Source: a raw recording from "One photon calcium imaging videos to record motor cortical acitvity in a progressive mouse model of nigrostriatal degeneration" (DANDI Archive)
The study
MitoPark mice, which gradually lose nigrostriatal dopamine neurons, and control mice are recorded repeatedly at several ages. The authors study motor cortical activity and skilled reaching as striatal dopamine declines.

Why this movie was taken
It is one recording of many in this longitudinal collection, not chosen for what it shows. Control mouse ncb2061, 18-week age point, moves freely in a reach-to-grasp session; reach times are not given. Virally delivered CaMKII-GCaMP6f (brighter when calcium rises as a neuron fires) labels excitatory neurons of primary motor cortex, listed as layer 5 corticospinal cells, seen from the side through a prism lens with a head-mounted one-photon microscope. Left: fluorescence with out-of-focus glow; any vessels look dark. Right: same field, local dF/F minus its 25 px blur, which removes field-wide changes, zeroed at each pixel's 25th percentile, black -0.6% to white +6.9%; vessel edges can also show with motion or width changes. Recorded at 20 Hz, 7 raw frames averaged per movie frame (about 0.35 s), so fast events are blurred. Excerpt of 59.45 s from a longer session. No motion or bleaching correction here; scale not recorded; the view may be rotated or mirrored.

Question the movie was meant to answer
Which spots in this field change in brightness during the session, when, and how are they distributed in space and time?

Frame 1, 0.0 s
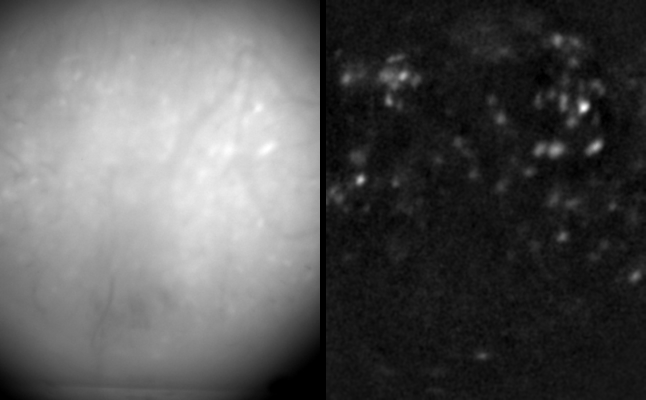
Excitatory neurons of primary motor cortex, listed as layer 5 corticospinal cells, carry motor output toward spinal circuits, here in a freely moving control mouse that serves as the comparison for animals losing dopamine. When such a neuron fires, voltage-gated channels admit calcium, which binds GCaMP6f and raises its fluorescence; pumps and buffers then clear the calcium over hundreds of milliseconds, so each spot's dF/F is a smoothed trace of recent spiking. The session asks which cells are recruited, when, and whether neighbours fire together; with no reach times, activity cannot be tied to a movement.

Already at the start a subset of the population is active. Several dozen compact, probably somatic spots stand above their own low baselines, gathered mostly in two groups on opposite flanks of the same half of the field, with weaker, scattered cells between them. The strongest lie in the denser group, including a closely spaced pair and an elongated spot that may be a tilted cell or two overlapping ones. The other half is nearly silent apart from an isolated spot or two, perhaps because it holds few labelled or in-focus cells. The raw fluorescence is mostly diffuse glow, presumably from out-of-focus cells and neuropil, crossed by thin dark lines that are probably vessels.

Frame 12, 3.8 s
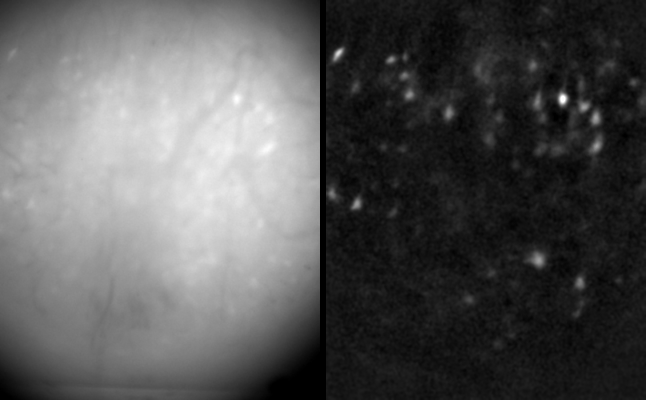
Firing passes from one set of motor cortical neurons to another, even among close neighbours. In the denser group, the brightest cell at the start stays high past 1.4 s and then declines, while a cell beside it climbs from about 0.7 s to become the strongest by 3.8 s; the raw fluorescence shows the same exchange. One member of the close pair and a cell just beyond it brighten together at 0.7 s, then halve over roughly 1.4 to 1.9 s. GCaMP6f usually decays faster after a brief burst, so continued, waning spiking may prolong these declines, but strongly filled GCaMP6 cells also decay more slowly [PMC4846379], so the decline alone does not show it.

Faint processes run roughly parallel from the two strongest somata, probably calcium-filled apical dendrites seen side-on, as expected of pyramidal neurons.

By 3.8 s, a few cells in the formerly quiet half are active, so it does hold labelled, in-focus neurons, though sparsely. This staggered turnover suggests different inputs or roles, but which movement it accompanies is unknown.

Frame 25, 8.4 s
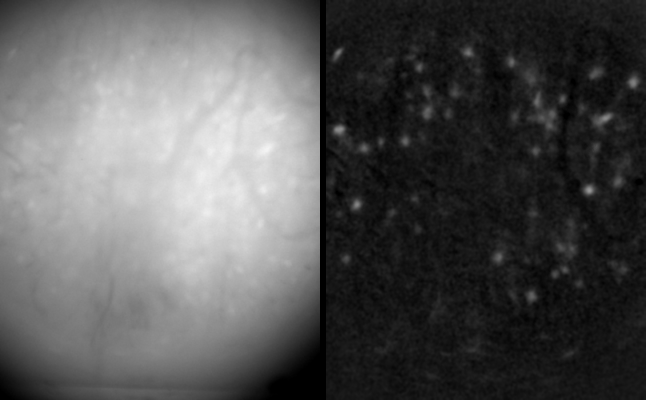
The neurons in view shift from a few strongly active cells to broader, weaker and still changing recruitment. The dominant cell at 3.8 s fades over about 3 s. Around 4.5 s its neighbours and some hazier patches brighten together, then mostly subside by about 7.7 s. This overlap could reflect shared input, though the haze probably includes out-of-focus cells and neuropil.

Near the lateral edge of the field, three neighbouring neurons are recruited in order along their row, but they do not peak in that order: the first, already active at 3.8 s, and the second both peak near 5 s, then the first brightens again to its maximum around 6.3 s, together with the third. All then wane. The row therefore mixes staggered onset with co-activation, as partly shared, repeated input would give; the spacing of the onsets is too slow for simple synaptic relay from cell to cell.

By 8.4 s other neurons are active, including one beside a vessel in the denser group and several in the sparse half, where the earlier brightest cell has faded. The dark curved line and ripple-like texture probably reflect tissue motion or vessel-width change, not silenced neurons, and may accompany movement by the mouse.

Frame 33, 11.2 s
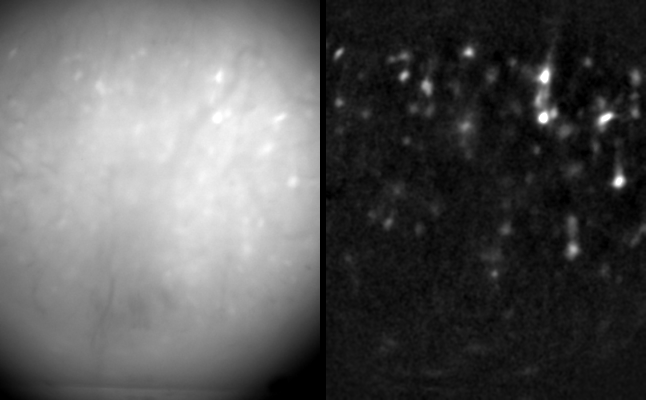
Firing now concentrates again in a few motor cortical neurons, which stay active together for a second or more. In the denser group, one soma brightens sharply between 8.7 and 9.4 s and stays high, while a second along the same line climbs more gradually to 11.2 s. A lateral cell also rises by 9.4 s and strengthens after 10.1 s. A second elongated source, several soma widths toward the presumed apical side of the one seen at the start, is active at 8.7 s, dims, then recovers strongly by 10.8 s, so this source is recruited repeatedly; the first elongated source stays near its baseline. These prolonged rises suggest sustained or repeated spiking, perhaps under partly shared drive, although their timing differs.

Several active somata have processes running toward the same side, strengthening the reading of parallel apical dendrites; the haze linking the bright pair could also include another cell.

Meanwhile, the vessel-side neuron and the earlier active cells in the sparse half fade. The dark curve and ripples largely disappear by about 10.1 s while the bright somata persist or grow, so motion alone is unlikely to explain their signals.

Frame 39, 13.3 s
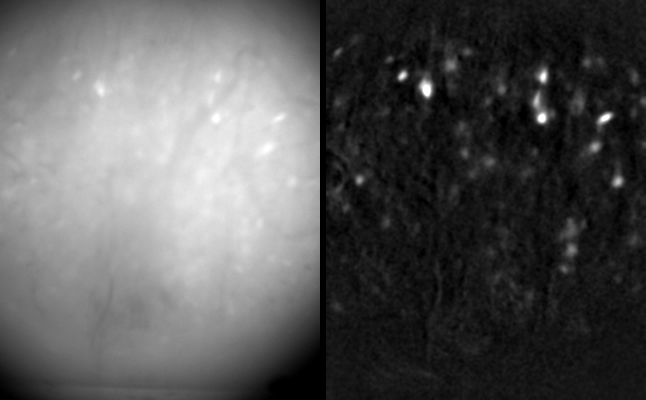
Recruitment spreads to the opposite flank while much of the earlier ensemble stays active. There, a source only moderately active at 11.2 s climbs over about a second to become one of the strongest by 12.2 s and holds that level. Its centre shifts by nearly half a soma's width as it brightens, before the tissue moves, so two overlapping neurons may be contributing in turn, each firing for part of the time. A nearby cell strengthens by 12.9 to 13.3 s, so these neurons may share some drive, though they rise at different times.

In the denser group, the lower soma of the bright pair and the second elongated source remain strong while the upper soma slowly wanes. The structure linking the pair persists as that soma dims, so it may be the lower cell's dendrite or another cell. The lateral neuron declines together with its process, supporting the view that they belong to one cell.

At the site of the first elongated spot, a neuron climbs late, also visible in raw fluorescence. The ripples and vessel outlines return at 13.3 s, suggesting renewed tissue motion, so faint new spots there are uncertain.

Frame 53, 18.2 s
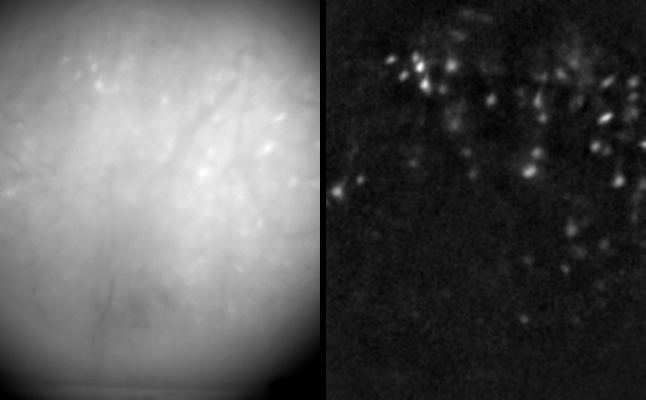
The active ensemble turns over again: prolonged responses wane and new neurons are recruited beside them. On the opposite flank, the brightest source moves about half a soma's width between 13.6 and 15.0 s, several times more than the tissue shifts, so one neuron probably hands over to an overlapping neighbour, which stays strong to about 16.4 s and then fades. A cell farther out peaks around 15 s, and cells just beyond the leader brighten from 17.5 s. The leader's thin process appears with the new neuron around 15.0 s, while ripples are strongest, but outlasts them and runs the same way as those seen earlier, consistent with an apical dendrite.

In the denser group, both somata of the bright pair decline, yet the source between them persists and becomes the strongest of the three. It is therefore probably a separate neuron rather than the lower cell's dendrite.

Nearby, activity again staggers along a row: the second elongated source dims, its neighbour peaks around 14 to 15 s, and the lateral neuron around 16.4 s. The second elongated source is recruited again by 18.2 s, suggesting separate bouts of drive. A sparse-half neuron peaks near 15.7 s and wanes.

By 18.2 s, a previously weak neuron below the pair rises sharply, also in raw fluorescence, as does one at the far edge. The ripples have subsided, making motion an unlikely cause.

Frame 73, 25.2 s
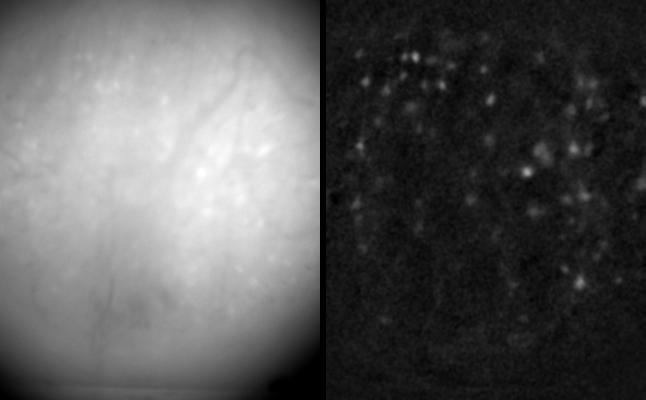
The strong ensemble at 18.2 s disperses, and firing shifts to weaker, more widely spread recruitment. By 19.2 s most active neurons have dimmed on both flanks and at the far edge, the most recently recruited ones to half or less and most others to about two thirds or more. A shared drop in drive would fit this decline, but ordinary calcium clearance after separate bursts could look much the same.

Two nearby somata in the denser group then part and rejoin: the lower dims while the upper strengthens by 20.6 s, after which both peak near 22.0 s and again near 24.5 s, the lower more strongly. They therefore probably receive input that is shared at some moments and separate at others. The second elongated source bends into a hook around 20.6 to 21.7 s before fading, favouring overlapping cells or processes over a single tilted soma.

By 24.1 s the opposite flank is active again, but through formerly weaker neighbours of its earlier leaders. Several sparse-half neurons brighten then, and a different one there is strong by 25.2 s, also in raw fluorescence. The tissue moves little during this stretch, so weak signal rather than motion is what limits confidence in the faintest new spots.

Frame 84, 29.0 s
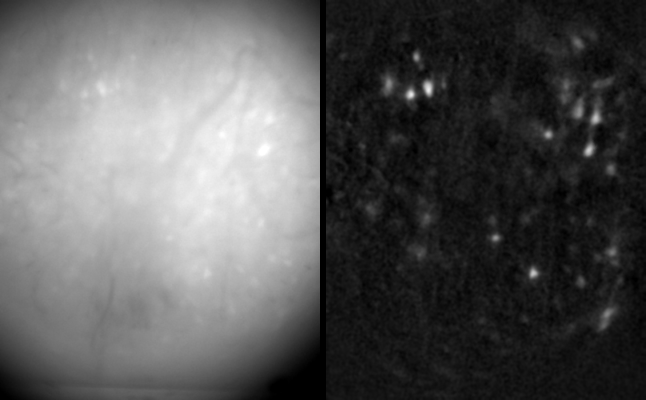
Weak, scattered firing condenses into a smaller, stronger ensemble drawn from both flanks, but its members join in stages. The last active soma in the denser group fades after 25.2 s and the strong sparse-half neuron shortly after, while opposite-flank neurons rise from 26.6 s. One becomes dominant by 28.3 s and stays bright; its neighbour strengthens by 29.0 s. Sustained spiking under partly shared drive would fit this build-up.

In the denser group, a source at the site of the first elongated spot brightens by 28.3 s, together with a thin process reaching toward another soma. It is centred roughly half a soma's width from the neuron active there at 13 to 18 s, so it is probably an overlapping neighbour, which supports reading that elongated spot as two cells. The other soma is bright by 29.0 s, so the link could be an apical dendrite passing it or overlap of two cells, not evidence of a synapse.

In the sparse half, one neuron peaks near 28.0 s and a second strengthens as it wanes; an elongated source near the edge also rises. Ripples around 25.5 and 27.6 s suggest motion, but the leading somata also brighten in raw fluorescence, favouring calcium activity.

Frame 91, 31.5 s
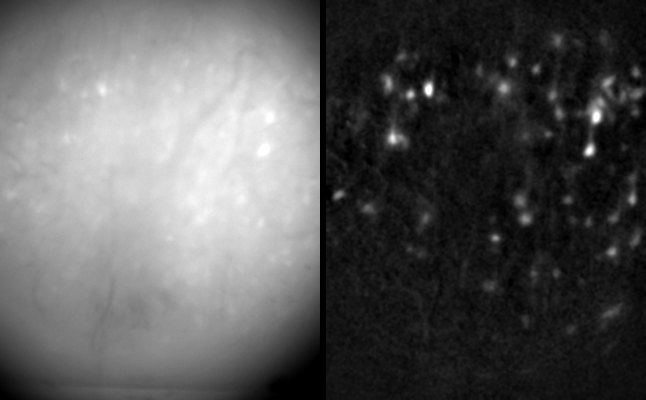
Recruitment broadens around a persistent core, as many moderately active neurons join those already firing. The opposite flank's leader stays bright throughout, while its nearest neighbour climbs to match it near 30.1 s and only then wanes. In the denser group, the lower soma holds and the soma its process reaches climbs to match it by about 30.1 s, also in raw fluorescence. Continued spiking probably sustains both, since calcium from a single brief burst should have decayed by now.

Between 30.1 and 30.8 s, several neurons in the formerly quiet gap between the flanks appear together, and others join at the lateral edges through 31.5 s. The tissue is nearly still, so this clustered onset suggests a shared input change, perhaps linked to behaviour, though that cannot be tested here. A neuron beneath the opposite flank builds from 30.1 s and is strong by 31.5 s.

Sparse-half neurons instead take turns: the strongest at 29.0 s fades within a second, an elongated cell with a faint process and a compact cell peak near 30.1 s, and another peaks around 30.8 s before its neighbour brightens.

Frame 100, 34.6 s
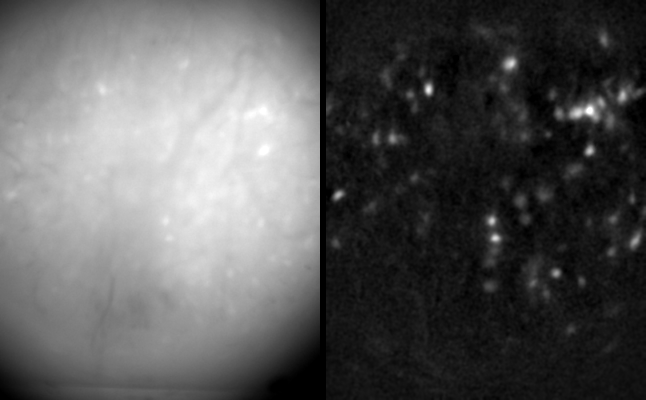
Motor cortical firing moves from the long-active core to a rapidly recruited local cluster. The opposite flank's leader and the denser group's lower soma stay strong until about 33.6 s, then both wane, the latter with its process, so their sustained drive probably weakens. The upper soma has already dimmed by 32.2 s. Between 33.6 and 34.3 s, a short row of sources beside it brightens together, also in raw fluorescence. The row runs across the direction of the presumed apical dendrites, so adjacent somata sharing an input change are likelier than one dendrite, though basal dendrites or overlapping cells could contribute.

In the gap between flanks, weak, hazy neurons are active from 32.2 to 32.9 s and fade before a different cell becomes strong by 34.6 s. Toward the sparse half, one neuron peaks near 33.6 s; a neighbouring pair then rises together, including a cell that had faded since 31.5 s. Recruitment there thus includes both turn-taking and co-activation.

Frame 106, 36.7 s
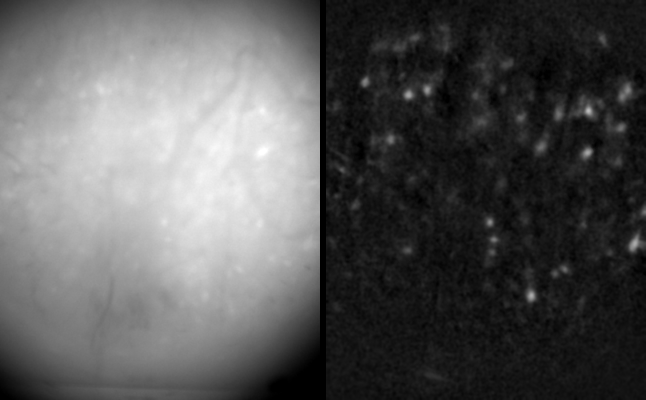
The local cluster's burst subsides and a smaller, more dispersed set of neurons takes over. The row in the denser group holds to about 35.3 s, then dims unevenly, one source outlasting the rest. The strong gap neuron and the hazy cells nearer the sparse half fade over the same second. This overlapping decline would fit a loss of shared drive, with falling firing and calcium clearance together setting its pace.

Toward the sparse half, a third source joins the active pair by 35.0 to 35.3 s, and all three then weaken but persist, so recruitment extends briefly along their line. On the opposite flank, an outer neuron rises at 36.0 s, before ripples signal tissue motion at 36.4 s, so calcium activity is likely; a cell beside its fading leader is stronger by 36.7 s. A sparse-half neuron appears at 36.4 s and strengthens as the ripples ease, favouring firing. The elongated spot emerging beside a vessel in the denser group is less certain.

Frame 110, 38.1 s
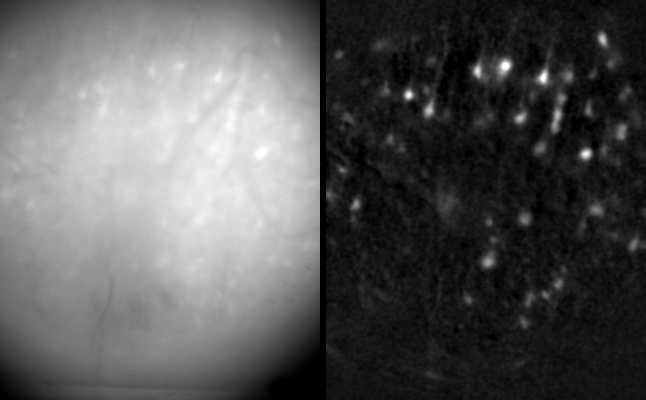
A broad set of motor cortical neurons is recruited within about a second, the strongest of them in the gap between the flanks. Three somata there emerge by 37.4 s and climb together to 38.1 s, as a neuron nearer the opposite flank brightens with them. The tissue is displaced slightly at the same time, so the mouse may be moving, but the gap somata gain severalfold in raw contrast, far beyond what so small a shift explains. Their shared rise suggests a common change in input, with continued spiking building up calcium. Thin parallel processes become visible as the somata brighten, strengthening the reading of apical dendrites filling with calcium; faint lines without a clear soma are less certain, because ripples run the same way.

Other neurons follow different courses. An opposite-flank cell peaks around 37.4 s, before the gap cells, and the denser group's lower soma dips, then rebounds by 38.1 s. In the sparse half, the strongest cell fades by 37.4 s while a round neuron and the far member of the short line rise.

The elongated source beside the vessel becomes a beaded column, perhaps stacked cells or a dendrite. Because it follows the vessel edge, a width change or motion could contribute.

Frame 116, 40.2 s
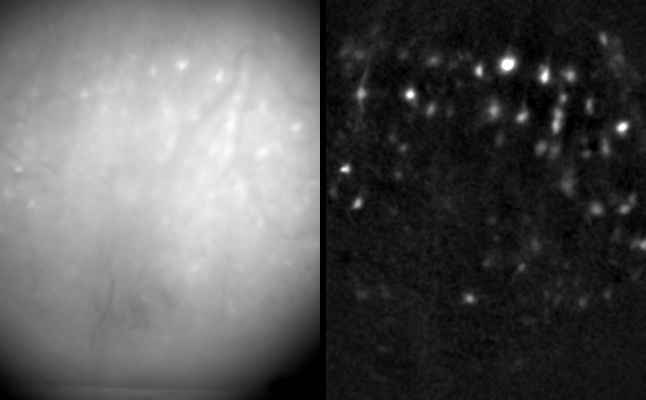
Motor cortical recruitment retreats from the sparse half and shifts toward the lateral edges, while the gap ensemble keeps firing and begins to separate. All three gap somata stay high or climb to about 39.2 s; one side neighbour then drops within less than a second, the other eases more slowly, and the middle soma remains the strongest at 40.2 s. A shared onset with unequal persistence suggests common drive at first, followed by cell-specific input or adaptation. The cell nearer the opposite flank fades with its process by about 39.5 s, the process first.

In the denser group, the lower soma declines from 38.5 s as a lateral neuron climbs to dominance by 40.2 s. Below them, two neighbours strengthen together to about 39.2 s, then weaken, consistent with partly shared input. The sparse-half line fades, but one neuron there persists.

Late in the interval, a neuron at the lateral edge below the opposite flank ignites by 39.9 to 40.2 s, also in raw fluorescence, and another appears on that flank with processes on both sides, perhaps apical and basal dendrites. Ripples, strongest around 39.2 s, clear by 39.5 s yet the beaded column persists, favouring calcium over transient motion, though vessel width could still contribute.

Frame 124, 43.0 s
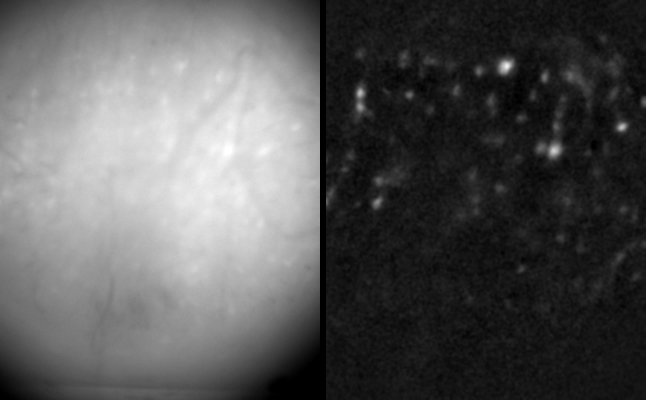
Motor cortical recruitment contracts as most of the ensemble at 40.2 s disengages, leaving a few persistent neurons and two late-recruited spots. The gap's middle soma stays the strongest there but wanes throughout, losing about half its raw contrast by 43.0 s, while its neighbours fade more completely; this slow fall probably reflects declining rather than steady spiking. The lateral-edge neurons near the opposite flank and most sparse-half cells dim by about 41.3 s, fitting a broad loss of drive.

Meanwhile, the opposite-flank neuron with a process on each side brightens sharply by 41.3 s, and a compact source appears directly beneath it by 41.6 s. That lower "process" is therefore probably a second soma, though a basal dendrite remains possible. The upper process largely disappears by 42.7 s while both spots persist; faster clearance in a thin dendrite could contribute.

In the denser group, a soma at the beaded column's base rises from 41.3 s, also in raw fluorescence, and holds as the column fades. Because the column was bright first, it is unlikely to be solely that soma's dendrite. Late hazy sources on the opposite flank, first seen amid ripples, are less certain.

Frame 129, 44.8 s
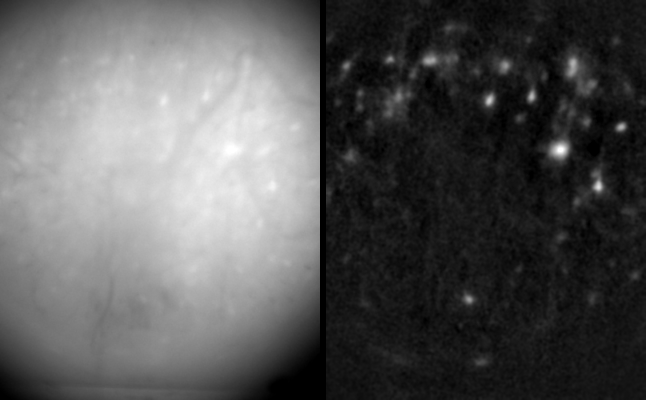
Motor cortical recruitment rebuilds across both flanks and the gap, again in stages. An opposite-flank neuron rises at 43.4 s and peaks by 43.7 to 44.1 s as the pair recruited there earlier fades. In the gap, the middle soma keeps waning while one soma below it climbs from 43.4 s and a second from 44.1 s; both are clear in raw fluorescence by 44.8 s. Neighbours are thus engaged a fraction of a second apart, suggesting partly separate drive.

In the denser group, the bright source at the column's base broadens and shifts sideways as it strengthens, while other somata stay in place. Tissue motion is therefore unlikely, and an adjacent, overlapping neuron has probably taken over. The column revives briefly, then fades as this source peaks, further separating the two. Hazy activity above it resolves into a compact spot. In a lateral pair, the upper source leads before the lower dominates.

A sparse-half neuron appears by 44.4 s and persists.

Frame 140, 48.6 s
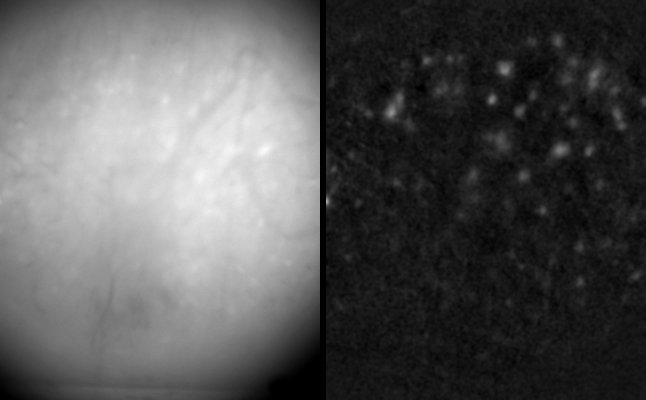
Motor cortical activity relaxes from a few strongly active neurons into weaker, more distributed recruitment that extends from the gap toward the middle of the field. In the denser group, the dominant source at the former column's base dims mainly between 45.5 and 46.9 s, then persists at a low level, suggesting reduced but continuing spiking. What remains is elongated, consistent with two overlapping cells. The nearby lateral pair wanes too, as do the two lower gap somata, while the soma above them recovers by 47.9 s.

Elsewhere, recruitment is briefer and staggered. An opposite-flank neuron sharpens at 46.2 s and fades by 47.9 s, before a source below it strengthens. In the sparse half, the earlier cell fades as another peaks around 46.9 s with a thin process along the common dendritic axis; both have largely decayed by 47.9 s, so they probably belong to one neuron.

By 48.6 s, several weak, partly hazy sources occupy the previously quiet middle. Ripples at 47.9 s leave the faintest uncertain, but compact somata there remain as the ripples ease.

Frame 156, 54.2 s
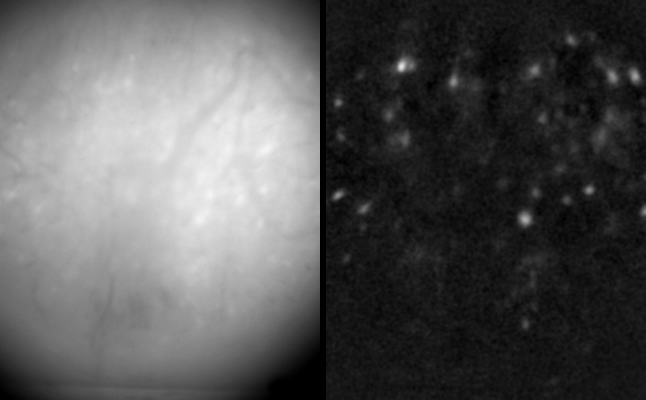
Motor cortical recruitment falls to a lull, then rebuilds as a sharper ensemble across the field. Most compact somata and the middle's hazy sources dim by about 49.7 to 50.4 s. A soma beside the vessel brightens at 51.4 s but largely decays by 52.5 s, when only weak activity remains. Reduced common drive would fit this lull: most of the decline comes before the curved vessel darkens, from about 50.0 s, and before the tissue shifts at 51.1 s, so neither readily explains its start. The vessel darkens without sideways movement, perhaps by widening, as cortical arteries do when mice run [PMC7556878], though a focus change remains possible.

Recovery begins toward the field's middle. A compact soma is strong by 52.9 s and peaks around 53.5 s with two neighbours; by 54.2 s it wanes while the round neighbour becomes dominant, also in raw fluorescence. It lies where the vessel-side neuron fired at 8.4 s, so single neurons are recruited again. Shared input may engage this group, but their spiking persists unequally.

By 54.2 s, somata farther up the presumed apical axis also ignite, one with a thin process extending that way. Two lateral neurons join as well, close to but distinct from the two active there at 49.7 s. In the sparse half, a spot appears beneath a faint column, perhaps its apical dendrite or overlapping cells.

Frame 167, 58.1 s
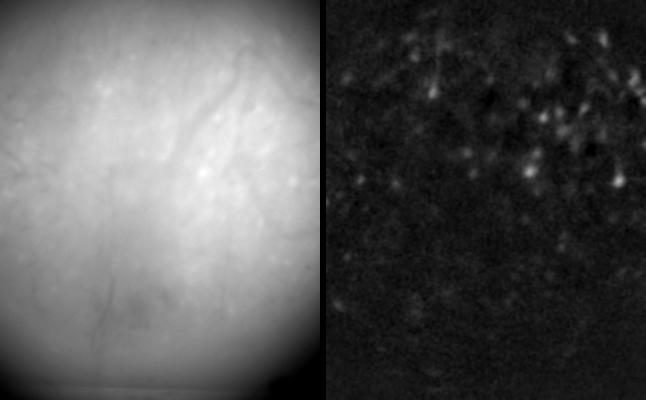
Motor cortical recruitment moves from the field's middle into the denser group, first through one leading neuron and then through a broader cluster. The middle's round neuron holds to 55.6 s, then wanes as the soma above it strengthens by 56.0 s; both are weak by 57.4 s. A vessel-side neuron in the denser group builds from 54.9 s to a peak around 56.0 s, also in raw fluorescence, and declines slowly, suggesting sustained spiking. Its neighbour joins by 56.7 s.

At 57.4 s, spots form a row across the presumed apical axis. Brief co-activation is possible, but those on one side are transient and in line, so an imaging artefact cannot be excluded.

By 58.1 s, new somata below and beside this cluster dominate. An edge neuron and one toward the opposite flank show processes along the common axis, consistent with apical dendrites.

The sparse-half spot fades by 54.9 s while a hazy patch at its column's top brightens, favouring separate, overlapping sources over one cell and its dendrite.

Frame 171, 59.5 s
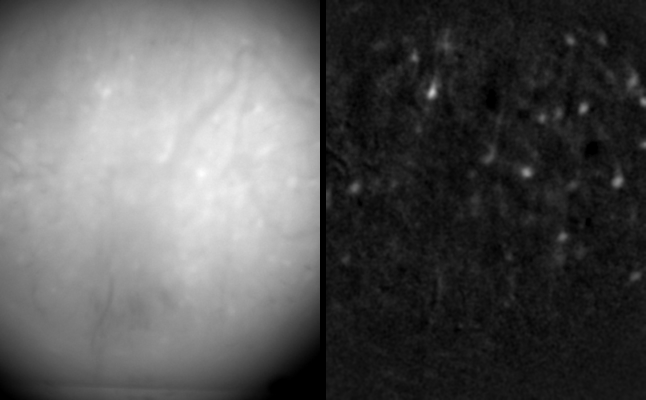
Motor cortical recruitment peaks in a few strong neurons across both flanks, then begins to thin as the excerpt ends. The opposite-flank neuron and the denser group's leader both brighten to about 58.8 s and then decline, the leader also in raw fluorescence, which would fit briefly shared drive across the field. The opposite-flank neuron's thin process brightens with its soma but fades more by 59.5 s, supporting an apical dendrite that probably clears calcium faster because of its larger surface-to-volume ratio.

The leader's upper neighbour brightens with it but fades while the leader is still bright, so their drive is probably only partly shared. Between the flanks, a weaker neuron emerges at 58.4 s, and its process along the common axis is clear by 58.8 s. Its hooked base at 59.5 s could be overlap or motion, since ripples return then, and the late spot toward the sparse half is similarly less certain.

Turnover thus continues to the end, with no fixed ensemble and no link to reaching testable here.

